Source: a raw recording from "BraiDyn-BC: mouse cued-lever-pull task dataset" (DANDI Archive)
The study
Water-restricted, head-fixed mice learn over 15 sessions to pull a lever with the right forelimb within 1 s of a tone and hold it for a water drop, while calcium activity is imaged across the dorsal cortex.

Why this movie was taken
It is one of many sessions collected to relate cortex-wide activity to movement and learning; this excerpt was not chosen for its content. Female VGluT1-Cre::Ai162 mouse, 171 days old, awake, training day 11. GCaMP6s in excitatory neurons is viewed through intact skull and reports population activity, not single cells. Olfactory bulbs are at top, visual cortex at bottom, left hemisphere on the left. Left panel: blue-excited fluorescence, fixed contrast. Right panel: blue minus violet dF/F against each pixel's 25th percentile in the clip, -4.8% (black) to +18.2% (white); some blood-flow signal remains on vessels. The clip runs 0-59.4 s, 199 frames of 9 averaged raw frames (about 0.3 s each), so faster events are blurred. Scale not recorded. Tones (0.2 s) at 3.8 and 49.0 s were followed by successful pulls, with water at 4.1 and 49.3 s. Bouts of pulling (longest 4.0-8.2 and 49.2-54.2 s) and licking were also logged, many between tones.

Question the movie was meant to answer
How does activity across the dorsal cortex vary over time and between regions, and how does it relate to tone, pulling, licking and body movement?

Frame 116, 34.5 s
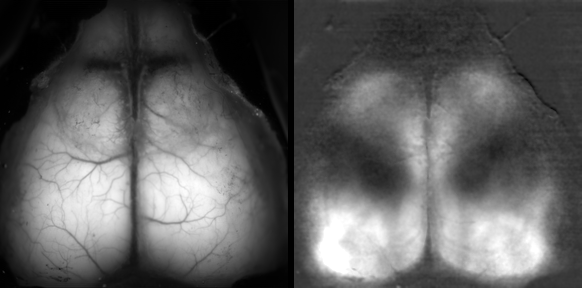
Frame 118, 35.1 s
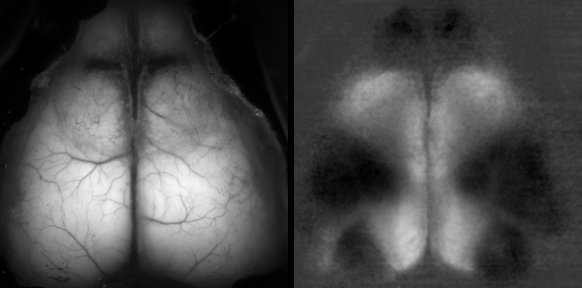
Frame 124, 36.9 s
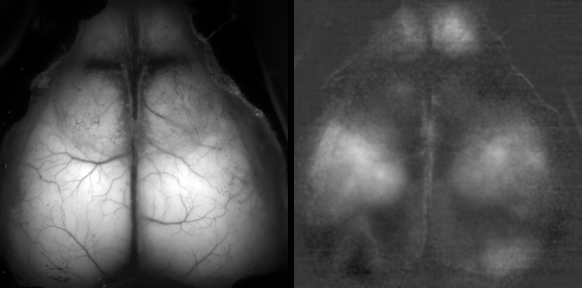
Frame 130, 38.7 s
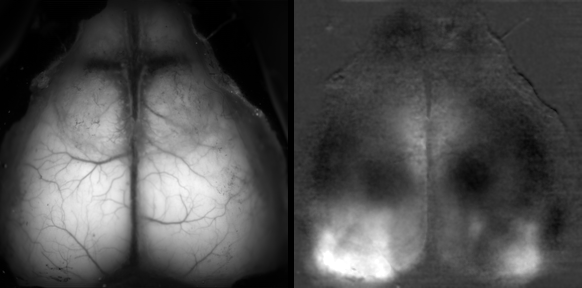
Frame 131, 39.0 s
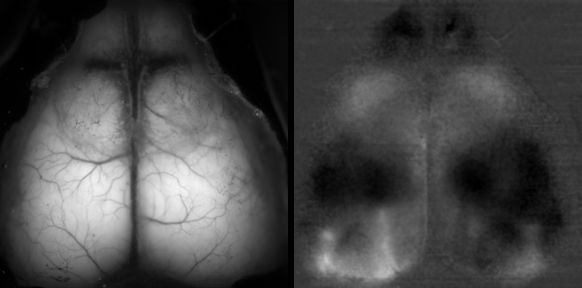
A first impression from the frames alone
Visual surges come with a brain or skull displacement opposite in sign to that seen during pulls. Seen: the right skull edge shows a dark line at the visual surges (2.7, 34.5, 38.7, 39.3, 47.4 s) but a bright line during pulling or strong body movement (7.8, 23.7, 40.5, 49.8, 50.7 s). Notes record the small shift but not that its direction seems to depend on state. Notes also say body movement is usually low at surges and that the shift cannot create the signal. Inference: surges may mark a specific bodily act, such as relaxation against the head bar, a breath, a blink or an eye movement, rather than random internal activity. Known from other mouse work: abdominal and postural muscle tension can move the brain, so opposite shifts could report tensing and relaxing.

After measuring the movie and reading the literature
Image shift at visual surges comes from alignment software
When the back of this mouse's cortex lights up, the whole picture, skull included, slides forward by about a fifth of a pixel, most likely because the alignment software mistook brighter brain for a moved head, and not because the mouse tensed or relaxed.

The first reader saw a thin line at the skull edge turn dark when visual cortex surges and bright during pulling, and proposed opposite bodily displacements, such as relaxing and tensing. The line is there and reports a shift: its polarity follows measured vertical displacement at r=0.94. All five large surges lie forward by 0.16-0.22 px. Pulling is less consistent: 6 of 18 bouts lie backward, 3 forward, 9 near zero.

The brain is not moving in the skull. Bone edges, vessels and visual cortex move together vertically, as do a scratch and a rail beyond the bone.

The likely cause is the alignment step. The authors estimated displacement from blue, calcium-dependent images against their time average and moved both channels accordingly. When visual cortex brightens, the image's weight moves backward even in a still head, and intensity-based alignment pulls the picture forward. Brighter somatosensory and frontal cortex does the reverse. The authors' shift vectors and exact settings were unavailable, so this cause is inferred.

A still average image brightened only by the activity map predicts the shift at r=0.90, against 0.24 for circularly shifted controls. Signs agree at 112 of 118 shift extrema across six movies. Aligning the displayed frames on fine structure recovers the shift in 6 of 6 movies (r 0.97-0.99), while unfiltered alignment barely sees it: the frames satisfy the intensity criterion with their edges out of place. Pulling and load add nothing once activity is included (82% of variance either way), although load is known only as 2 s means.

The forward shift at surges is not general. It occurs at 27 of 28 large surges in this mouse (three sessions) but 1 of 15 in three other mice, where somatosensory cortex was usually about as bright; the simulation predicts small shifts there.

Evidence against: horizontal deflections of about 0.1 px are poorly predicted and could be real movement. Some backward shifts are underpredicted. Mouse 99 fits weakly (r 0.56, signs 9 of 13).

Could processing have made it? Yes, the authors' motion correction is the proposed source. The nine-frame averaging only blurs steps, the 25th-percentile display only sets which shift looks dark or bright, and each clip is one minute of a longer session.

The surges are not made by the shift, which changes mean visual signal by about 0.5% against 8-16%. Steep edges can change by tens of percent, so borders and vessels carry an activity-locked error. The same bias is known in human fMRI (PMC12247554); only its occurrence in this dataset is added.

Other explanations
1) Real postural displacement, opposite in surges and pulls (about 4% as main cause). For: all 5 large surges are forward, the two long rewarded pulls backward; shift against load r=0.54. Against: pull and load add nothing once activity is in the model; only 6 of 18 pull bouts are backward; features beyond the bone move equally; forward surges are nearly absent in three other mice (1 of 15). Load is known only as 2 s means, so brief acts are untested. 2) Brain moving inside the skull (under 1%): bone and vessels move together. 3) Edge brightness change without motion (under 1%): r=0.94 with displacement. 4) The shift creates the V1 surge (under 1%): -0.2 px changes mean V1 brightness by -0.46% before violet subtraction, against surges of about 8-16%. 5) Horizontal component is true residual motion: cannot tell (horizontal against pull r=-0.26, load 0.09).

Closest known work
Nearest: PMC12247554 (opened). Resting global brain activity biases fMRI rigid motion estimates through front-back and top-bottom asymmetry; it cites Freire & Mangin 2001 and Freire et al. 2002 for task activation. Same mechanism. Differs: human BOLD fMRI. What is left as new is only that it occurs in this wide-field GCaMP dataset, at 0.03-0.08 px SD. PMC9265215 (opened): for one-photon imaging, high-pass filters before registration and notes that population activity changes spatial features relative to the template; no activity-locked shift in the passages read. PMC12307678 (opened): the method, bias not mentioned in passages read. Brain motion from abdominal tension: two searches did not retrieve the work the reader recalled.

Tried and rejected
Phase-concentration test for a 0.1 px grid: broad, not decisive. Predicting horizontal displacement: r 0.38-0.40 in the main movie, -0.09 to 0.12 elsewhere. Quantising the prediction to 0.1 px: r 0.897 against 0.908. V1 plus S1 regression alone explains 76% of variance against 81% for the simulation, 83% together, so the simulation is not much better than a two-region description. Frame-wise V1 against shift is r=-0.55 in mouse 105, but only 1 of 7 of its surges is forward, so the correlation overstated the repeat. First simulation call failed on a library argument. Violet displacement could not be measured separately.

